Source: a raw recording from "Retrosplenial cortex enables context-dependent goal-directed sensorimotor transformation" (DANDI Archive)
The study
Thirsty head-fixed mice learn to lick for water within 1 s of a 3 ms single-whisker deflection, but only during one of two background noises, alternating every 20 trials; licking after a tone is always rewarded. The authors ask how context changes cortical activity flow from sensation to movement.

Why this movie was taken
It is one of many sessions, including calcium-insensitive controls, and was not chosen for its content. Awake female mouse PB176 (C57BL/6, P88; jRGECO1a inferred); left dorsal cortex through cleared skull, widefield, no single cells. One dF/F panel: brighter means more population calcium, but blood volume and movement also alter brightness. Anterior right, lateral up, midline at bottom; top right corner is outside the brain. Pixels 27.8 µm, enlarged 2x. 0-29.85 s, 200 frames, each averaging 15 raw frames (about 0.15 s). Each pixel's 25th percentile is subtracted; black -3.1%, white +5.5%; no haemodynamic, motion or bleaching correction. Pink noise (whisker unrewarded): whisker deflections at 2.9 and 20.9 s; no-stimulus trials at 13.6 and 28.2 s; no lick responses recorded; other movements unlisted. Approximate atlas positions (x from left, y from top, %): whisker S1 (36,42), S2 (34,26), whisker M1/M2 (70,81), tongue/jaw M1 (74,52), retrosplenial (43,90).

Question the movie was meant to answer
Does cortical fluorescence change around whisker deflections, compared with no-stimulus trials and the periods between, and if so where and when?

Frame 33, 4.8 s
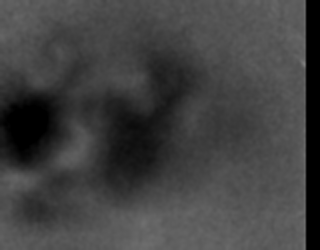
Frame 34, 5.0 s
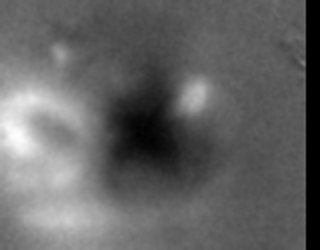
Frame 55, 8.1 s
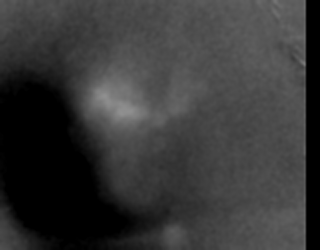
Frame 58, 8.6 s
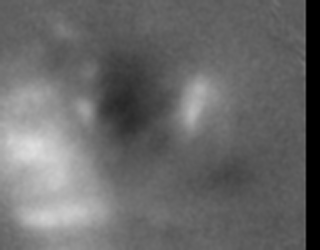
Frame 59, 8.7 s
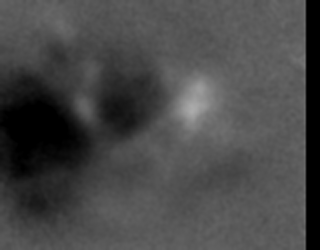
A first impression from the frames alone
Fast posterior alternation may belong to a still-animal state. Seen: the below-range posterior lows at 4.8, 8.1-8.9, 12.9 and 13.3 s all fall in a stretch when the brain's edge is nearly still, apart from a small displacement just before 8.1 s. The edge is displaced at 0-2.5 s, when no such alternation appears, and again from 13.8 s, when posterior cortex rises and wanes without falling below baseline. Inference: quiet immobility may permit synchronous thalamocortical pauses, and movement or arousal may abolish them. The large low at 26.7 s, near a displaced edge, is a partial exception.

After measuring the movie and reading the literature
Fast visual-cortex flicker in mouse: probably known rhythm
In one of four calcium films, the back of an awake mouse's cortex flipped between dark and bright within 0.15 s in four short bouts, probably a rhythm already known from resting visual cortex; whether it depended on the mouse being still could not be established.

Mouse visual cortex, when the animal rests awake, often falls into a rhythm of a few cycles per second. The reader saw posterior cortex flash dark and bright and suggested that stillness permits this.

The tests that the stillness claim needs came out mixed or against it, and the decisive ones (pupil, face and whisker video) cannot be run here. With frame-to-frame edge motion there is no effect at any threshold (p 0.17-0.42), and with edge displacement p runs from <0.006 to 0.37. Of 19 fast frames, 18 are in still time, but 61% of the movie is still and there are only 4 bouts. Only 3 of 10 still segments contain fast frames. A whole-field motion index points the other way, though activity may leak into it. Movement at 13.8 s is followed by the end of a bout, but movement at 7.95 s by the start of the largest. None of 3 other calcium movies has more fast power when still, and the same mouse in another session sat still for over three seconds without a bout. Edge displacement is also an indirect proxy for behaviour.

The alternation itself is real. The posterior region moves from the display floor to about +3-4% within a frame. It maps to posterior cortex and a retrosplenial strip, with almost nothing in far lateral or frontal cortex, and does not follow the edge trace (r=0.10). A tdTomato control shows fast dips too, but with whole-field dimming, vessel edges and glare. The reader's statement that nothing falls below baseline later fails after about 18 s.

Processing shapes what is seen. Averaging 15 raw frames cannot create a focal 6% reversal, but it blurs and aliases it: the apparent 2.5 Hz could be 4.2 Hz, and 5-6 Hz would need implausible amplitude. Display clipping hides the depth of the lows, and subtracting each pixel's 25th percentile sets where 'below baseline' lies. The 30-s excerpt holds one main cluster.

The best explanation, about 65%, is the known 3-6 Hz visual-cortex rhythm; neural origin, frequency and state are inferred, and thalamic pauses are untested. The nearest paper opened, PMC6367010, reports V1 3-6 Hz epochs in waking immobility that vanish with movement. PMC12894671 shows spontaneous V1 5-Hz bouts with similar retrosplenial oscillations in widefield voltage imaging, and PMC7758730 links 3-6 Hz visual power to disengagement and small pupil. The source-paper passages searched do not report it. What remains is one undersampled example of a known rhythm, in one of four calcium movies, with an unproven link to stillness.

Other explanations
1) Chance overlap of 4 bouts with a movie that is 61% still: about 45% for the edge link alone. For: threshold dependence, null frame-to-frame test, 0 of 3 other calcium movies. Against: p<0.006 at one threshold.
2) Drowsiness or disengagement sets the bouts, overlapping the best explanation: about 40%. For: 7 of 10 still segments without fast frames; PMC7758730 links 3-6 Hz power to engagement and pupil. Against: no arousal measure.
3) Slower 2-3 Hz delta-like fluctuation, not the 3-6 Hz rhythm: about 15%. For: apparent peak 2.5 Hz needs less amplitude. Against: reversals within one frame.
4) Motion, light or frame artefact: about 5%. For: bouts at 8.1 and 26.7 s begin within 0.75 s of edge movement, fine-field rho +0.42. Against: focal map, edge r=0.10, no duplicates; the control's disturbance looks different.
5) Haemodynamics: about 3%. Against: at least 6% reversal in 0.15 s.
6) Epileptiform or spike-wave-like discharge: about 7%. For: large swings. Against: posterior, not generalised; no electrical record.
7) Light-evoked visual oscillation: about 5%; no recorded visual stimulus, not excluded.

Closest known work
NEAREST: PMC6367010 (Neuron 2019; passages opened): 3-6 Hz epochs in V1 during waking immobility that 'vanished' once the mouse moved, n=19 mice. Same claim; electrodes, no such task.
PMC12894671 (Commun Biol 2026; passages opened): widefield voltage imaging, awake head-fixed mice; spontaneous 5-Hz bouts in V1 with similar retrosplenial oscillations. Same place and pairing; voltage, haemodynamic correction, treadmill.
PMC7758730 (Curr Biol 2020; passages opened): widefield GCaMP, 3-6 Hz power in visual cortex in enforced quiescence, higher before misses and with small pupil. Same modality and similar design; power varies with engagement without overt movement.
PMC8018737 (abstract only): familiarity-evoked 5-Hz oscillation in V1; evoked, not spontaneous.
Intracellular 3-5 Hz work recalled from memory was not found. Left as new: nothing beyond one further example in jRGECO1a.

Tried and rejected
Tests needed and run: stillness threshold sweep, bout-level counts, per-movie still tests, movement-onset test, leave-bouts-out, boxcar simulation. Outcomes against the claim: frame-to-frame motion null; fine-field index reversed; of 9 movement onsets, the two largest changes go in opposite directions (7.95 s up, 13.8 s down), so movement does not simply abolish alternation. Envelope correlations: displacement rho -0.44 (p 0.056), frame difference -0.02, fine field +0.42. Positive control: the same edge index rises in the licking movies and around 2.9 s in rec_16213850. Cannot be run: pupil, face and whisker video, other sessions at 100 Hz, thalamic recording.

